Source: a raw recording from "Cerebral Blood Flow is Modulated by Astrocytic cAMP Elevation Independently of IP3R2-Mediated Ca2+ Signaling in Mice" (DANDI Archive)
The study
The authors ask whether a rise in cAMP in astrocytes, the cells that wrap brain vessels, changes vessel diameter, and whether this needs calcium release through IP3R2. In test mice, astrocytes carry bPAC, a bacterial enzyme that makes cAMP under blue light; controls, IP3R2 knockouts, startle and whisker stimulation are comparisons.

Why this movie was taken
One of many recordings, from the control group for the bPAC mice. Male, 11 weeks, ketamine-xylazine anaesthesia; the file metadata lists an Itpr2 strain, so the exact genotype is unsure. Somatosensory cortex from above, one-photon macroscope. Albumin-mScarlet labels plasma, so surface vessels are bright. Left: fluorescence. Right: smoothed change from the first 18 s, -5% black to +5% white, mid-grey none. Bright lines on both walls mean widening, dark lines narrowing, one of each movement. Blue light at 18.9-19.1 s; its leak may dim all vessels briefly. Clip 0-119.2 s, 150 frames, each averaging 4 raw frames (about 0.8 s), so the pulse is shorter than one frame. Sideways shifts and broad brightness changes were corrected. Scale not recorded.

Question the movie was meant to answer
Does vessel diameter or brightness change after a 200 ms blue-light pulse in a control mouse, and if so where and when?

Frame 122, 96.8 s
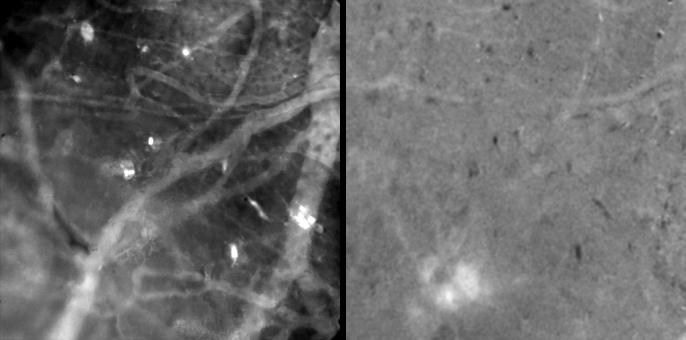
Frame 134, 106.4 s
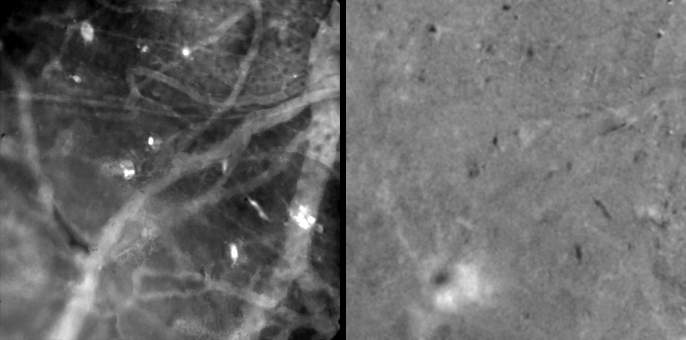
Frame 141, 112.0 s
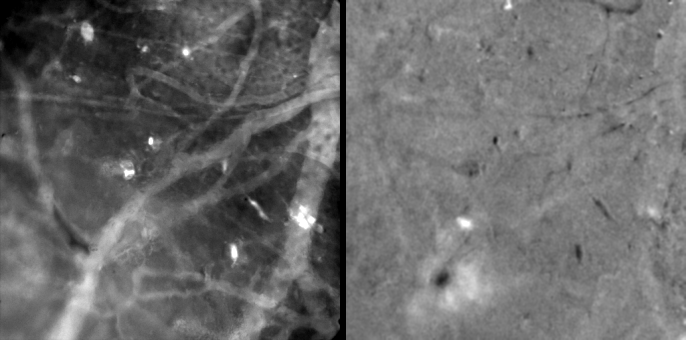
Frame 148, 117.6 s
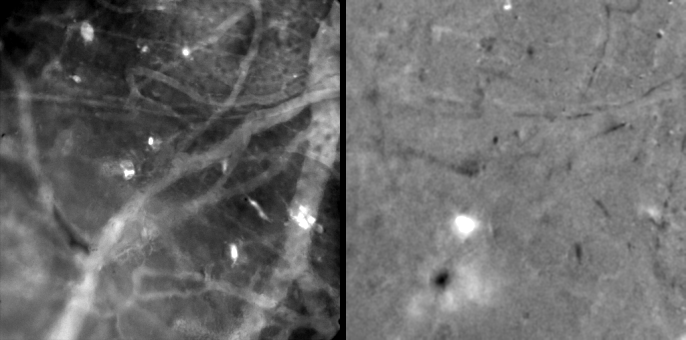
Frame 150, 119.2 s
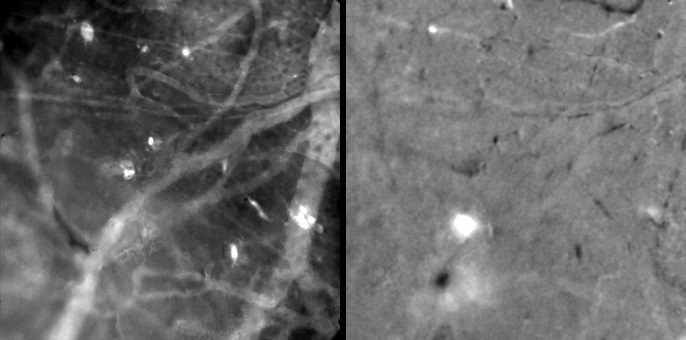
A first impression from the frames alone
A new plasma-label spot starts as a short oblique line and becomes a growing, soft-rimmed round signal that does not wash away. Seen: at 106.4-108.8 s the first sign is a short thin bar oblique to the long vessel, not a round dot. By 112 s it is compact, and by 117.6-119.2 s it is round, saturates the map and is still growing, with a faint short arc beside it on the far side. It has no matching line on an opposite wall. Inference: the bar-then-disc sequence fits a tiny vessel segment filling first and albumin then spreading around it, as in a spontaneous microleak. A small vessel restarting flow or rising into focus is also possible. Onset about 87 s after the pulse makes a direct light effect unlikely.

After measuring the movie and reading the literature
Albumin probably leaks from one surface-vessel point
In one recording of one anaesthetised control mouse, a fluorescent blood-plasma protein brightened at one point on a surface vessel, first as a short bar and then as a spreading spot, and another recording of the same field shows a much larger stain there, most likely a small leak seen as it began.

Three things limit this finding. It is 1 event in 1 movie of 1 mouse; no depth stack, second tracer, scale or acquisition time was available; and two measurements do not fit simple leakage. The bar first shortened, from 7.7 to 5.1 px, before the spot widened. In another recording of the field, rec_16130184, fine texture near the stain became more contrasted, 1.051 against 0.938 +/- 0.028 in random rings, as a clearer window could cause.

Albumin-mScarlet should stay in the blood, so a new spot that keeps growing is a candidate leak. The observation holds. At pixel (118, 224), on the lower long vessel, signal emerges at frames 132-133 and is firm at 105.6 s, z 5.9 against a largest earlier deviation of 3.5. The first sign is an oblique bar across the vessel. It becomes a compact spot, then widens: half-height radius grows from 4.9 to 7.1 px and the tail from 0.01 to 0.14 of the centre. From frame 141, chosen after the fact, variance grows equally on both axes. Signal is still being added when the clip ends. A lumen filling to a fixed outline would not do this.

In rec_16130184 a stain centred on this point is about eleven times larger in area and in signal. I infer it is later because trends at the end of this movie continue into it. In both movies dark and bright pixels gain similar amounts of light at the same distance, which favours added dye over an optical gain. Dye beneath a patterned layer of bone or dura could reconcile this with the texture result, but that is untested. I put leakage at about 75% and optics at about 13%.

Movement and focus are unlikely. Frame averaging, resizing and shift correction cannot create the bar; broad-brightness division might alter the stain's outer skirt. No comparable onset appears in 3 of 3 movies of other fields or mice. The pulse is an unlikely trigger: the delay is 87 s, and a second focus in 184 rises before its pulse. Vessel layer and cause are unknown.

The source paper could not be read; its record mentions no leak. Nearest opened work, PMC3197572, shows plasma discs growing after laser rupture of arterioles. What remains new is an unprovoked onset beginning as a bar, seen once. It is a modest result, a caution for plasma-label measurements near this site.

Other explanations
1. Change in the optics above the vessel (saline film, wetting or drying of thinned bone), about 13%. For: texture gain in 184; brightness patches and a dark hole wander nearby. Against: added light does not scale with base brightness in either movie; surrounding sharpness steady.
2. Small vessel refilling or recruited, about 7%. For: first sign is a bar, which first shortens. Against: outline not fixed; the 184 stain covers ground between vessels.
3. Focus or tissue movement, about 3%. Against: shift at most 0.08 px, sharpness steady, no bright/dark pair at the spot.
4. Clump or thrombus in the lumen, about 2%. Against: the 184 stain far exceeds the lumen.
5. Triggered by this pulse: unlikely, 87 s delay. The second focus in 184 at (127, 224) rises from frames 21-23 (16.0-17.6 s), before its pulse at 18.9 s, so it gives no support to light as trigger. A cumulative effect of earlier light is untested.
6. 184 came first, and the stain cleared and restarted: not excluded. Far-field brightness differs (6461 against 6192), but this does not settle the order.

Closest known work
Nearest: PMC3197572, passages opened: laser rupture of single penetrating arterioles in mouse cortex. Same: a plasma disc grows from one point (119 um by 3 s, rapid to 30 s, 504 um at 0.5 h). Differs: laser-made, arteriole, dark red-cell core; here no dark core is evident at the point and no injury was delivered in the clip. Left as new: only the unprovoked onset and the bar-shaped first sign, in 1 event.
PMC12543165, passages opened: real-time single-vessel barrier leakage by two-photon imaging in seizure and inflammation models; perivascular averages, not the start of a point leak in what I read.
PMC9606131, passages opened: liver-made albumin plasma label with barrier permeability tested after LPS; no point leak in the passages read.
PMC10487464, passages opened: same label, thinned skull, blue LED, awake mice; diameters in the passages read.
PMC3620435, not opened, search abstract only: drug-induced dural plasma extravasation measured by tracer accumulation.

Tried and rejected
Displacement as the source of the arc: no local shift.
Whole-field focus change: sharpness flat.
Pulse-locked second focus in 184: rejected, it rises before the pulse.
Fixed-outline filling: scaled early shape explains the end with R2 only 0.80.
Blob search in five albumin movies: this event is the largest at +5.78%; other main-movie peaks reach 2.57%, 184 1.76%, 180 1.09%, 177 1.03%, 148 0.62%.
Texture-gain test: went against added light in 184. In the main movie it is indistinct, 1.005 against 0.991 +/- 0.013, 90th percentile.
Processing: averaging 4 raw frames (0.8 s) blurs time but cannot make a 14 s rise; resizing and sideways-shift correction cannot make a one-sided spot with added signal; the right panel's smoothing and clipping round the disc, so shapes were measured on the left panel. Division by broad brightness could distort the wide skirts, mainly in the 184 stain, but not make the narrow bar. The clip ends (raw frame 830 of 1600) while the spot grows, so its later course was not seen.
Diffusion coefficient: not derived, no scale.

